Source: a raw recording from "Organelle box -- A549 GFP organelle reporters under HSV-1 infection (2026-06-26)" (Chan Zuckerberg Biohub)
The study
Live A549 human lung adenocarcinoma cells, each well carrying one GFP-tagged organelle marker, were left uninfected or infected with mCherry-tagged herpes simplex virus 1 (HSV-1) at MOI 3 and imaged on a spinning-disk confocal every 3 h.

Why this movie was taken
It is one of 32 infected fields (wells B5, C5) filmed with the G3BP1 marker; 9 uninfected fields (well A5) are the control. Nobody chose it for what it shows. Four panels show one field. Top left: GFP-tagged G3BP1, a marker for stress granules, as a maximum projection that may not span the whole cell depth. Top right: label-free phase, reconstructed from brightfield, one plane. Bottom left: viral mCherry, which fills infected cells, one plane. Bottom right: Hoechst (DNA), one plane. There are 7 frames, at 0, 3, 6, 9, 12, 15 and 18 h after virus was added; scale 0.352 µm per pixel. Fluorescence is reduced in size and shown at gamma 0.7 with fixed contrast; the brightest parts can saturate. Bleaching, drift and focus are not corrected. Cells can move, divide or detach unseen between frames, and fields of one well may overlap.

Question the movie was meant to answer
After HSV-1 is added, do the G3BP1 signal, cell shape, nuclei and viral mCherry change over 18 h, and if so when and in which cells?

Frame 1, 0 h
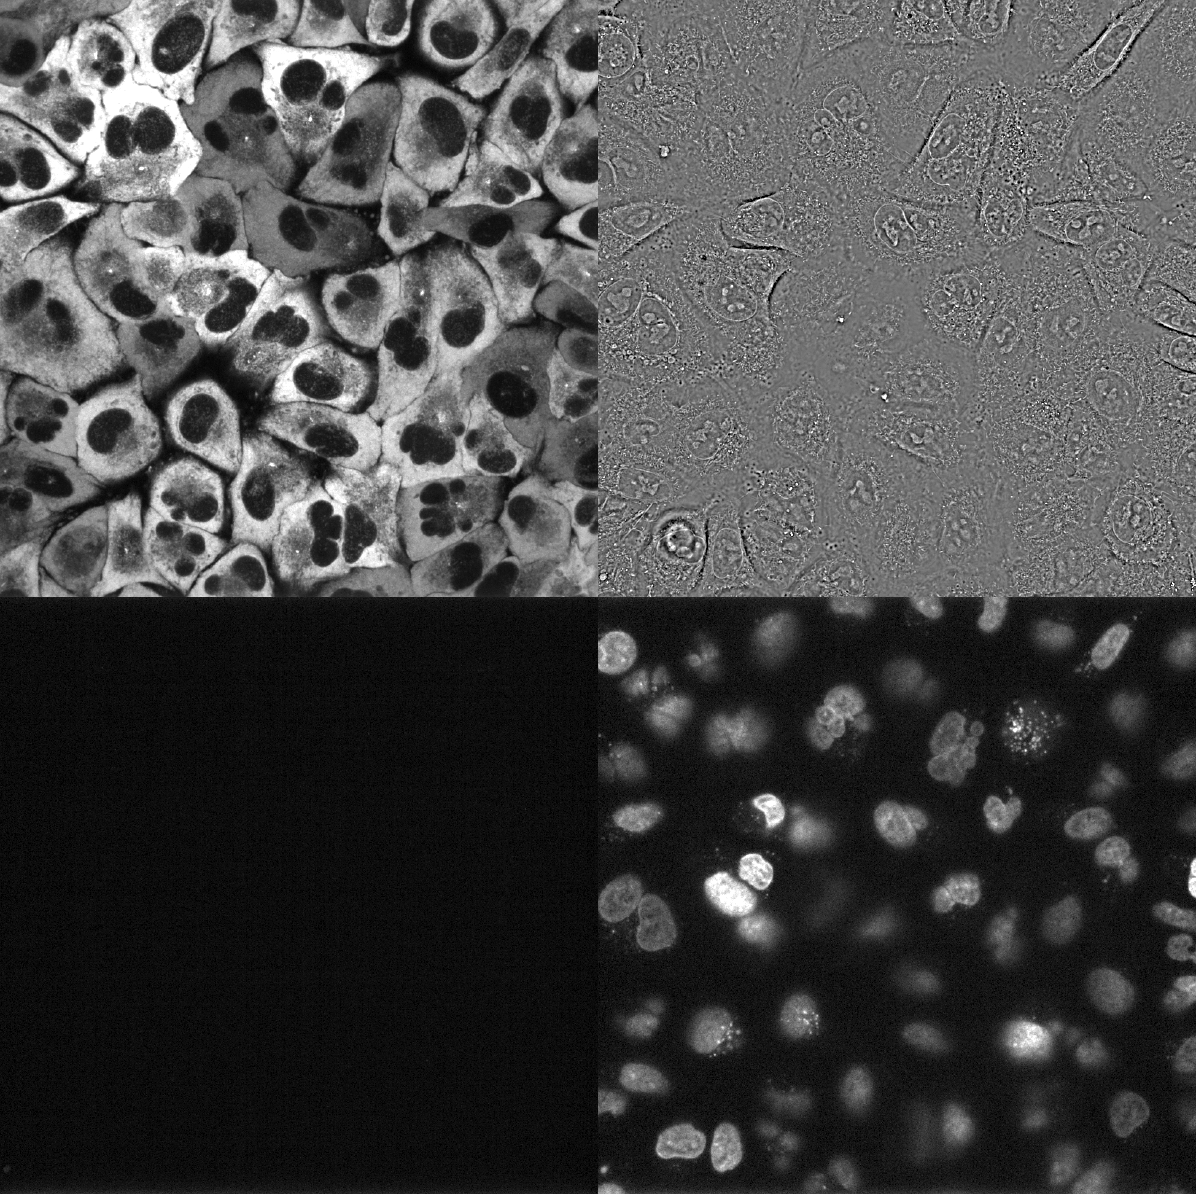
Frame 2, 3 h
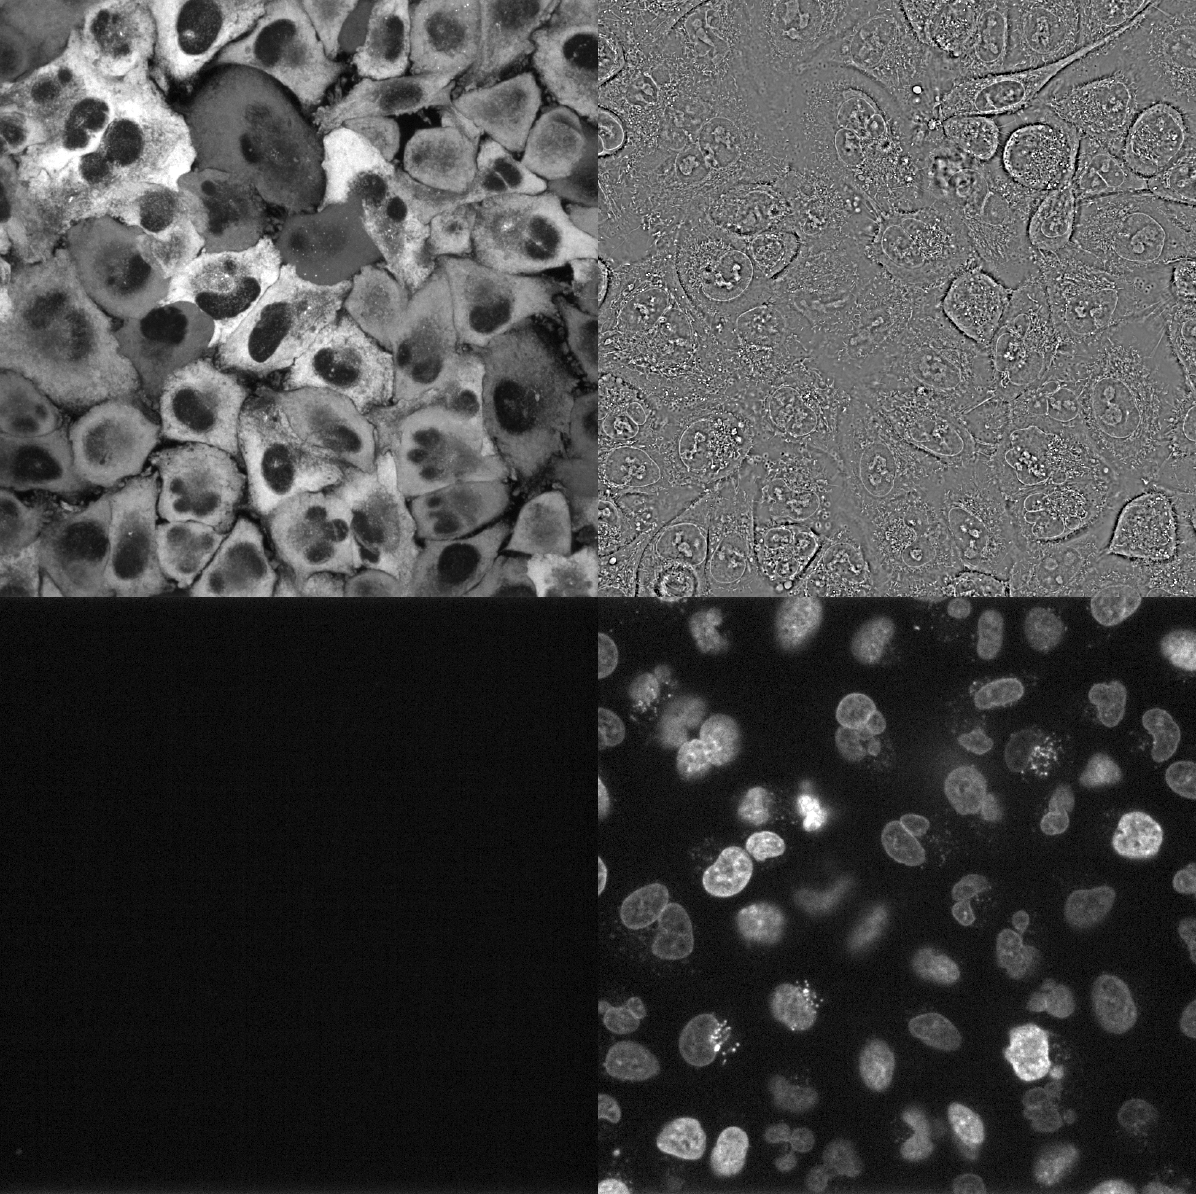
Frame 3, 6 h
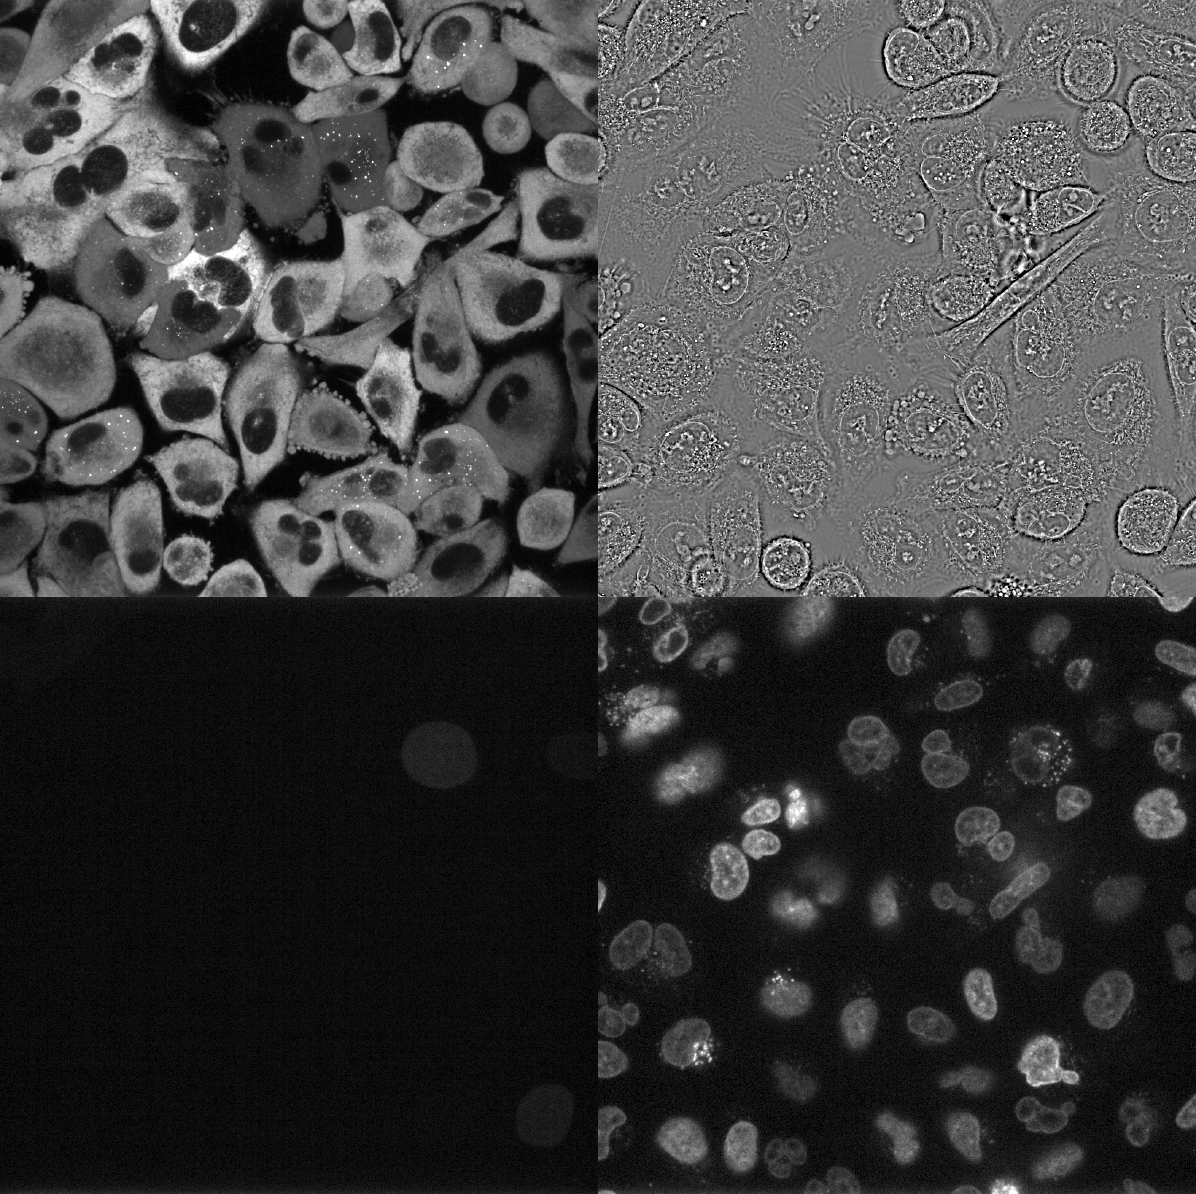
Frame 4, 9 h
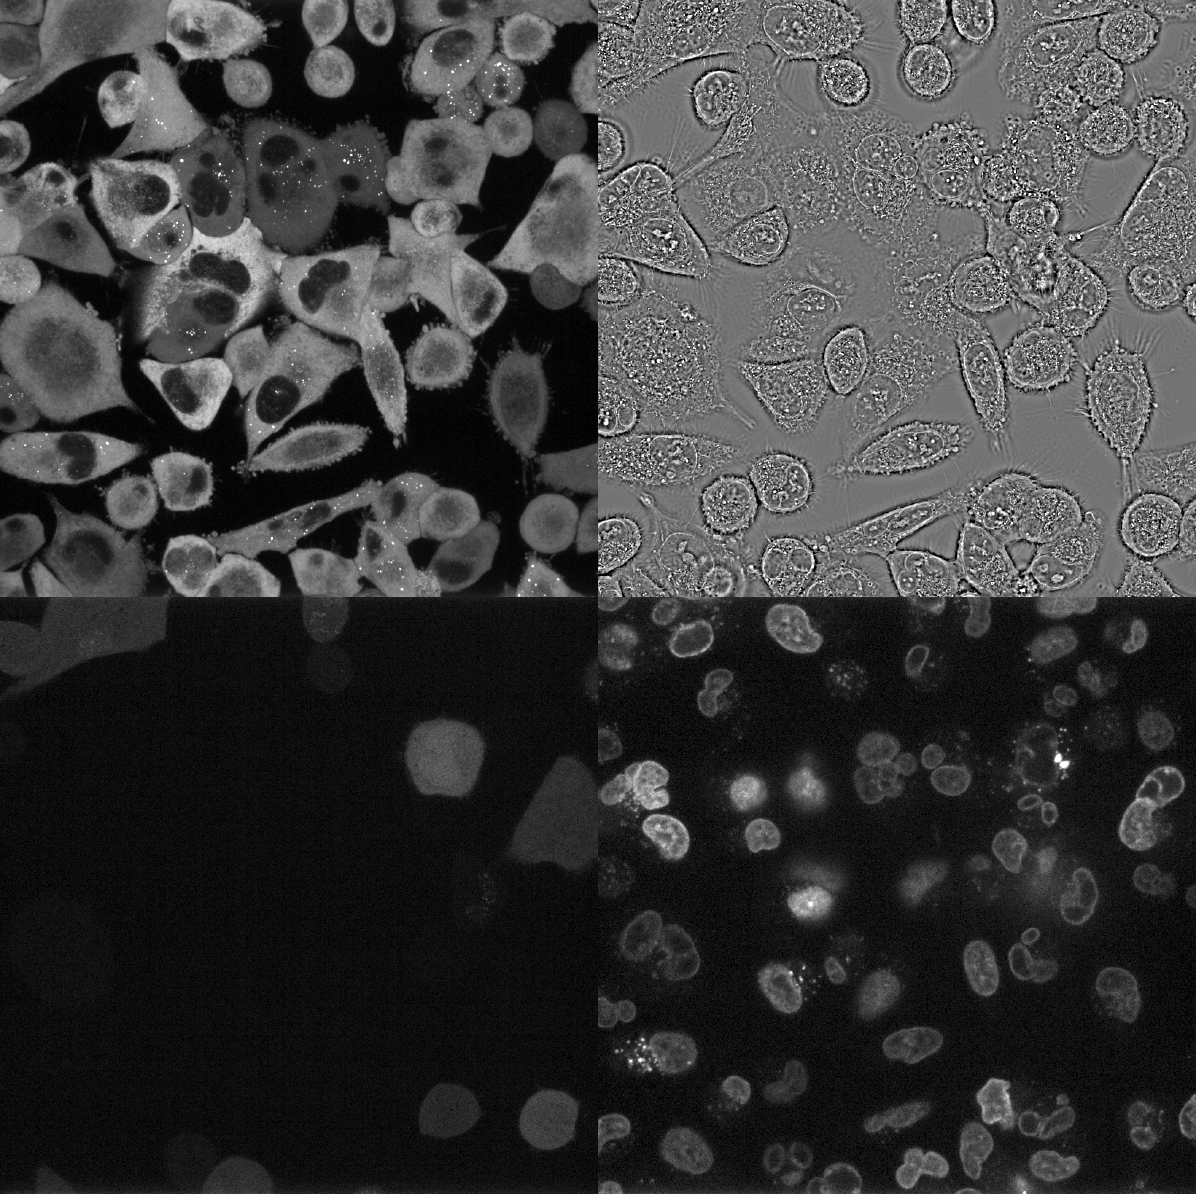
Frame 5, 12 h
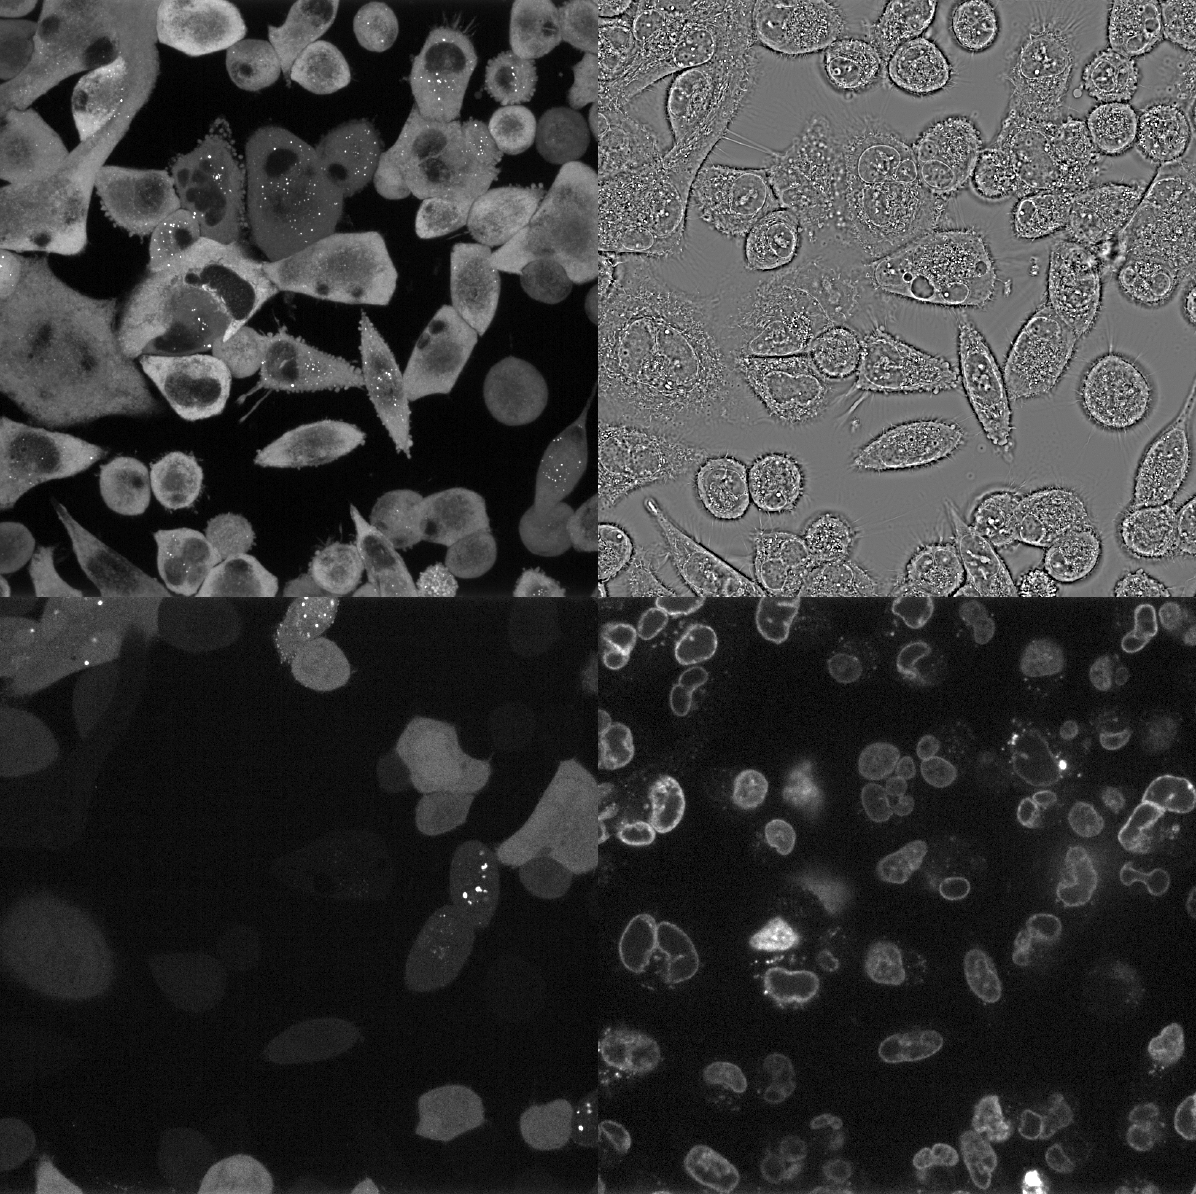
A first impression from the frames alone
Cells with Hoechst-positive specks before infection seem to be the ones that form G3BP1 foci, and one stays mCherry-negative longest. Seen: the upper-right cell has a cluster of Hoechst specks from 0 h and still has them at 18 h. By position it matches the cell near the top that holds scattered G3BP1 foci at 12-18 h and lacks clear mCherry at the end. The lower-left speck-bearing cell lies where a granule-bearing cell is seen at 6 h. The notes treat specks and granules separately. Known: cytosolic DNA can activate cGAS-STING, G3BP1 can promote cGAS activity, and interferon raises PKR. Inference: DNA already in the cytosol may prime these cells to arrest translation and delay viral expression. Engulfed apoptotic debris, mycoplasma or autofluorescent inclusions could also explain it. Two cells matched by position between panels are weak evidence, and most granule-bearing cells have no obvious specks.

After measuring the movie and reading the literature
DNA-dye specks do not reliably predict granules
A few lung cells carry DNA-dye specks beside the nucleus from the start of filming, but of six such cells followed by hand only two made stress-granule-like dots and then showed virus late, while two others were among the first to light up with virus.

The tests this claim needs came out against it or cannot be run. Speck-bearing cells did not form foci detectably more often (6/21 versus 26/143 at 6 h, p=0.25) or express virus later (4/21 versus 15/143 mCherry-positive at 6 h, p=0.27). Whether the specks are DNA, or any sensor is active, cannot be tested here.

The specks themselves are real. The upper-right cell has a cluster of 36 at 0 h and can be followed to 18 h; lower left has two such cells, not one. They occur in every other movie opened, including both uninfected fields, so infection is not required.

The key outcome was misread. The upper-right cell is not mCherry-negative longest: it is the brightest of 61 nuclei at 6 and 9 h and stays positive. It was evidently confused with a granular, late cell nearby. Its G3BP1 foci appear only from 12 h, after viral expression, so cannot have delayed it.

I followed six speck cells by hand in three infected fields. Two show foci and then late mCherry, as proposed: the larger lower-left cell, and a cell in C5_1 with 11 foci at 9 h and mCherry rank 48 of 51 at 12 h. That second cell blebs at 9 h, so ill health is a rival cause. Two do the opposite: upper-right, and a C5_1 cell ranked 4 of 49 at 6 h and 1 of 51 at 12 h with no prior foci. The other two fit neither. These were conspicuous cells, not a blind sample. The pooled test is also imprecise, since about half the flagged cells look like nuclear texture and one forward link jumped to a neighbour. A subset or modest effect is therefore not excluded.

GFP is not consistently raised at speck positions, so specks and foci are probably different objects. Single-plane Hoechst and mCherry, and the GFP projection, can hide signal or assign a neighbour's foci, but cannot create the upper-right cell's mCherry over five frames.

Best explanation: specks are an incidental feature of some A549 cells; by inference, dye-loaded or autofluorescent lysosomes or engulfed debris.

No paper accompanies the data. The nearest work, PMC13431489, links HSV-1, STING and G3BP1 puncta in HT1080 cells; PMC12839087 and PMC7536198 make DNA-to-G3BP1 signalling plausible. PMC10374626 found no early pre-existing state favoured by HSV-1 with its markers. The only new part would be prediction of outcome from specks, which is not supported here.

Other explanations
(1) Cytosolic DNA primes cGAS-STING/G3BP1, arrests translation and delays virus. For: 2 of 6 tracked cells (LL, C5_1 blebbing); published plausibility; slightly more foci in flagged cells. Against: 2 of 6 are among the earliest mCherry cells, LM has no foci, pooled tests null, DNA nature of specks untested. About 5%.
(2) Specks mark EARLIER viral expression. For: UR and C5_1 lower-left; 4/21 vs 15/143 mCherry+ at 6 h; low same-frame p values at 6 h, from a detector that also counts nuclear texture and virus-altered chromatin. Against: p=0.27 at 6 h and 1.0 at 9 h with specks scored at 3 h; LL and C5_1 blebbing are late. About 5%.
(3) Specks and foci are the same broad-spectrum debris. Against: no consistent GFP or mCherry enrichment at specks. About 3%.
(4) A dying or stressed cell: the C5_1 cell blebs at 9 h with a very bright nucleus, so its foci and weak mCherry may reflect poor health, not DNA sensing. Plausible for that cell; untested.
Speck identity (inference): lysosomal dye/autofluorescence or engulfed debris most likely; mycoplasma and micronuclei less likely (few cells affected; tens of specks per cell).

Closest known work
Nearest: PMC13431489 (opened passages): G3BP1 supports STING responses to cytosolic dsDNA and HSV-1; HSV-1 (MOI 1, 24 h) gives G3BP1 puncta with reduced translation in HT1080, needing replication. Same: HSV-1 and G3BP1 puncta. Differs: HT1080; in the passages read, pre-existing specks are not used to predict cell outcome. That prediction would be the only new part, and it is not supported here.
PMC12839087 (opened passages): transfected dsDNA or DNA damage induces stress granules via STING-PERK-G3BP1; no infection-outcome test in passages read.
PMC7536198 (opened passages): G3BP1 promotes cGAS association with cytosolic chromatin fragments in senescent fibroblasts; fixed cells, no virus.
PMC10374626 (opened passages): single-cell HSV-1 heterogeneity including A549; early on, with its markers, no pre-existing state preferred by the virus; specks not scored in passages read.
PMC9894866 (abstract opening only): ruptured micronuclei and cGAS.

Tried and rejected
Tests the claim needs. 
(a) Do speck cells form foci more often? Run: 6/21 vs 26/143 at 6 h, p=0.25; null. 
(b) Do they express mCherry later? Run: 4/21 vs 15/143 positive at 6 h; null, numerically opposite. 
(c) Same objects? Run: no consistent overlap. 
(d) Are specks DNA, and is cGAS/PKR active? Cannot be run. 
(e) Blind scoring of all 32 fields: cannot be run; 4 infected and 2 uninfected fields used. 

Rejected: simple difference-of-Gaussian foci counts did not separate uninfected from infected fields; the ring-checked detector does. One threshold in a check gave lower foci at 3 h in speck cells (p=0.01), discarded with that detector. Excluding specks over the nuclear mask missed known speck cells. Same-frame speck-mCherry p values (<0.01 at 6 h, up to 0.01 at 9 h) favour earlier mCherry but count nuclear texture and infection-changed chromatin. The automatic 9-h link for C5_1 x144,y93 jumped to a mCherry-bright neighbour (25.3; hand-tracked value 0.6), so that flagged cell is miscounted as mCherry+ at 9 h in; correcting it gives 4/16 and does not create a delay effect beyond 35/101. Main x48,y88 could not be followed past 6 h. 

Processing artefacts: specks move with their cells over frames, so not fixed noise. Single-plane Hoechst and mCherry can hide specks or virus out of plane; the GFP maximum projection can place a neighbour's foci over a cell. Neither produces UR's mCherry, seen in five consecutive frames. Gamma inverted before measuring; GFP saturation at most 1.6%.

